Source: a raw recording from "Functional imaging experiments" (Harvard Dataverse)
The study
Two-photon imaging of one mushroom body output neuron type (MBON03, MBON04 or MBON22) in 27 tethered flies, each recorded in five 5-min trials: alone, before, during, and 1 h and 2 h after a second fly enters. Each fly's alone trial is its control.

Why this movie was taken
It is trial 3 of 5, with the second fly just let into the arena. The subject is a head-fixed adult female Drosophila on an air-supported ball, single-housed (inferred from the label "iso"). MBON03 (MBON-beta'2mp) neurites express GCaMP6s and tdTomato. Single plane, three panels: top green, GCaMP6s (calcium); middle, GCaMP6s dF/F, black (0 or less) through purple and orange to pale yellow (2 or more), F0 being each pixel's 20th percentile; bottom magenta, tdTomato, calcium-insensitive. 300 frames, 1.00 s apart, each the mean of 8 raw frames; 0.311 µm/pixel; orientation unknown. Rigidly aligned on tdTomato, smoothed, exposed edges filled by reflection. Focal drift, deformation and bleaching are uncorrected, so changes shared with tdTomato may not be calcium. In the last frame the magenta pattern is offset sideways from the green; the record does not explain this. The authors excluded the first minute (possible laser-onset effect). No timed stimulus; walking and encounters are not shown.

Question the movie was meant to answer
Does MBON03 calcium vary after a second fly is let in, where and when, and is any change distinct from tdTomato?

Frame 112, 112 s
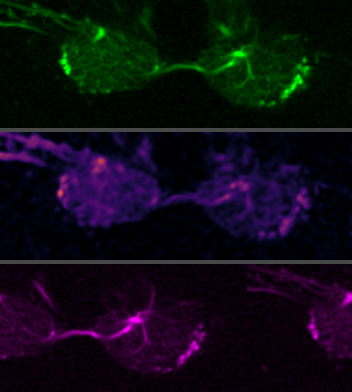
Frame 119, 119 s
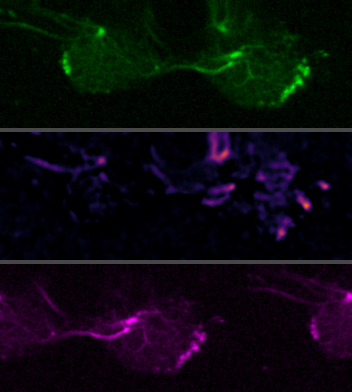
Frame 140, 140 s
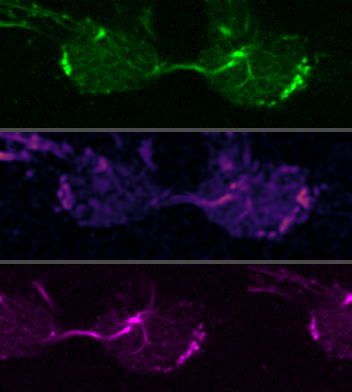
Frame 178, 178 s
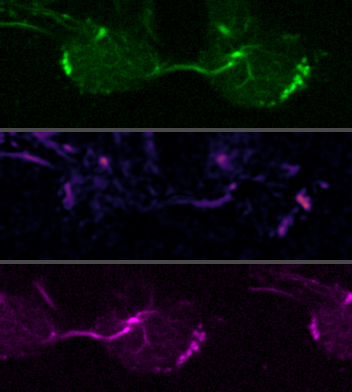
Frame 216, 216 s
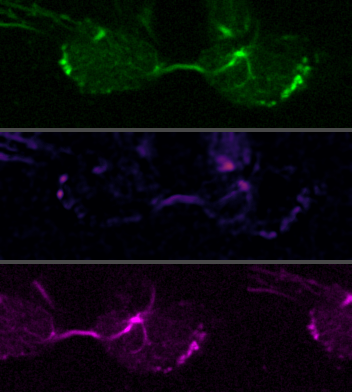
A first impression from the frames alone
Calcium rises often seem to follow, by about 1 to 4 s, a brain jump to the split-trunk depth. In the sheets the split-trunk slice at 137 s precedes the bilateral rise at 140 s. The split trunk at 283-284 s comes just before the rise that the notes place at 285-286 s, and the one at 206 s comes before the rise they place at 207-209 s. The notes add similar pairs: 107-108 then 110-112 s, 126 then 127-131 s, 259 then 260 s, and 294 then 297 s. Exceptions exist: 101 s, and 119 s, after which both meshworks stay low at 120 s. The summary found no relation to depth within the same frame, but that does not test a lag. If the jump marks a body movement such as proboscis, leg or abdominal contraction, MBON03 could be receiving a movement-linked or state signal about a second later (inference). This was picked after seeing the data, and jumps are frequent, so chance is a serious alternative.

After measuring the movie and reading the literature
Neuron calcium tends to lag brain movement
In one head-fixed fly, calcium in both arbors of a memory-centre output neuron tended to be slightly higher 1 to 4 seconds after the brain shifted toward one depth, clearly in four of five recordings and before any companion arrived, but most single shifts were not followed by a rise and no body movement was seen.

Three needed tests could not be run: other flies, behaviour, and raw 8 Hz frames. One that could be run came out weak. Over five trials, only 40 of 130 shifts to the split-trunk depth precede a fast calcium rise within 1-4 s, where chance gives 32.8 (p 0.049). The main movie, where the idea arose, gives 12 of 27; no other trial passes at that threshold. "Jump, then rise" is therefore not a rule, and many of the pairs listed by the first reader (seen) would occur by chance.

A graded version is better supported. The brain moves recurrently along one depth axis in all five trials, with irregular 6 to 15 s cycles. The shifted magenta pattern is a constant roll and was corrected. Depth and the bilateral GCaMP/tdTomato level are almost unrelated in the same second (pooled r 0.08), positively related when depth is read 1 to 5 s earlier (to 0.27), and negatively in the reverse order. Against surrogate depth traces with the same rhythm, this holds in 4 of 5 trials; the 2 h trial is not significant (r 0.09, p 0.081). Pairing depth of one trial with calcium of another abolishes it.

Could processing create it? Each frame averages 1 s and is a single plane, so a focus change alters brightness in the same frame, not 3 s later; noise shows almost no smearing in time. The lag survives a same-frame depth model. At equal depth, frames with a more split-ward recent history are 8 % brighter pooled, but only two trials pass singly, and the main movie does not (4 %, p 0.14). tdTomato lags slightly too, but not once green is removed, while green still lags without tdTomato in 4 of 5 trials. This suggests green leaking into red; deformation outside the model remains possible.

The cause is untested. In the main movie calcium already climbs before the jump, and over the trials each signal helps predict the other, so a shared motor or arousal drive is as likely as feedback from movement. Slow GCaMP6s prevents claiming a neural delay. Company is not required, since alone and before show it. That depth reports body movement is inference.

Walk-linked activity in fly brain and mushroom-body neurons is known (PMC10168698; PMC6395010). What is left as new is a weak lagged link to brain depth in MBON-beta'2mp of one fly. The archived treadmill data could test it, and comparisons of social state in this neuron might need to account for movement.

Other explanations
1) Depth, deformation or shared optics (about 0.15). For: tdTomato also lags (0.11, p 0.0003; matched-depth 1.7 % against 10.1 % in green), and PC1-3 may miss some deformation. Against: after removing green from tdTomato the positive lag is gone (-0.09; slightly negative, two-sided p 0.0007), whereas green keeps it after removing tdTomato (0.20). This fits green leaking into red (red-on-green slope 0.11-0.17, 0.29 in alone), though leakage was not measured directly. Same-frame r is only 0.08; the depth model explains 4-24 % of variance.
2) Common state driving movement and MBON03, without feedback from movement: fully compatible; part of the best explanation.
3) MBON03 or its drive first, movement after: not excluded.
4) Selected pairs and chance (about 0.1): chance accounts for most single pairs, since 32.8 of 40 hits are expected. It does not account for the pooled lag. Two unrelated rhythms: phase-randomised and cross-trial controls are against it.

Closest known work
Nearest opened: PMC10168698 (passages): spontaneous walk is accompanied by a global change of brain activity; it matches components to mushroom-body compartments and cites dopamine neurons there correlated with walking. Same: movement-linked activity without stimulus. Differs: walking was measured; the passages read do not treat MBON-beta'2mp or brain depth. Left as new: only the lagged relation to brain depth in this one cell type in one fly.
PMC6395010 (passages opened): activity rises with walking, strongly in dopamine neurons; movement artefacts shown in GFP controls.
PMC10076225 (passages opened): ascending neurons carry walking, grooming and proboscis-extension signals to the brain; a possible route.
PMC4416108 (abstract only): MBON-beta'2mp in odour memory.
PMC6986700 (abstract only): activating some MBONs inhibits proboscis extension; a lead for the reverse direction.

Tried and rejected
Event counts: weak (40 of 130 against 32.8), carried by the main movie where it was first noticed. Matched-depth test: significant singly in 2 of 5. tdTomato alone: not a clean negative control; its positive lag vanishes once green is removed. Midline tissue green: pooled 0.08, p 0.006, but -0.09 in the main movie; 0.21 in 1 h is unexplained and may include glow from the neuron. Injected signals: lag-2 and lag-0 versions differ by 0.11-0.16, but one-trial baselines wander by more than 0.1, so single-trial values are rough. Granger-type test: both directions. Temporal smoothing by processing: dark-corner noise is nearly uncorrelated between frames (green r 0.00-0.05, red -0.01 to 0.09), so smoothing is essentially spatial. Not runnable: other flies, 8 Hz raw frames, behaviour.

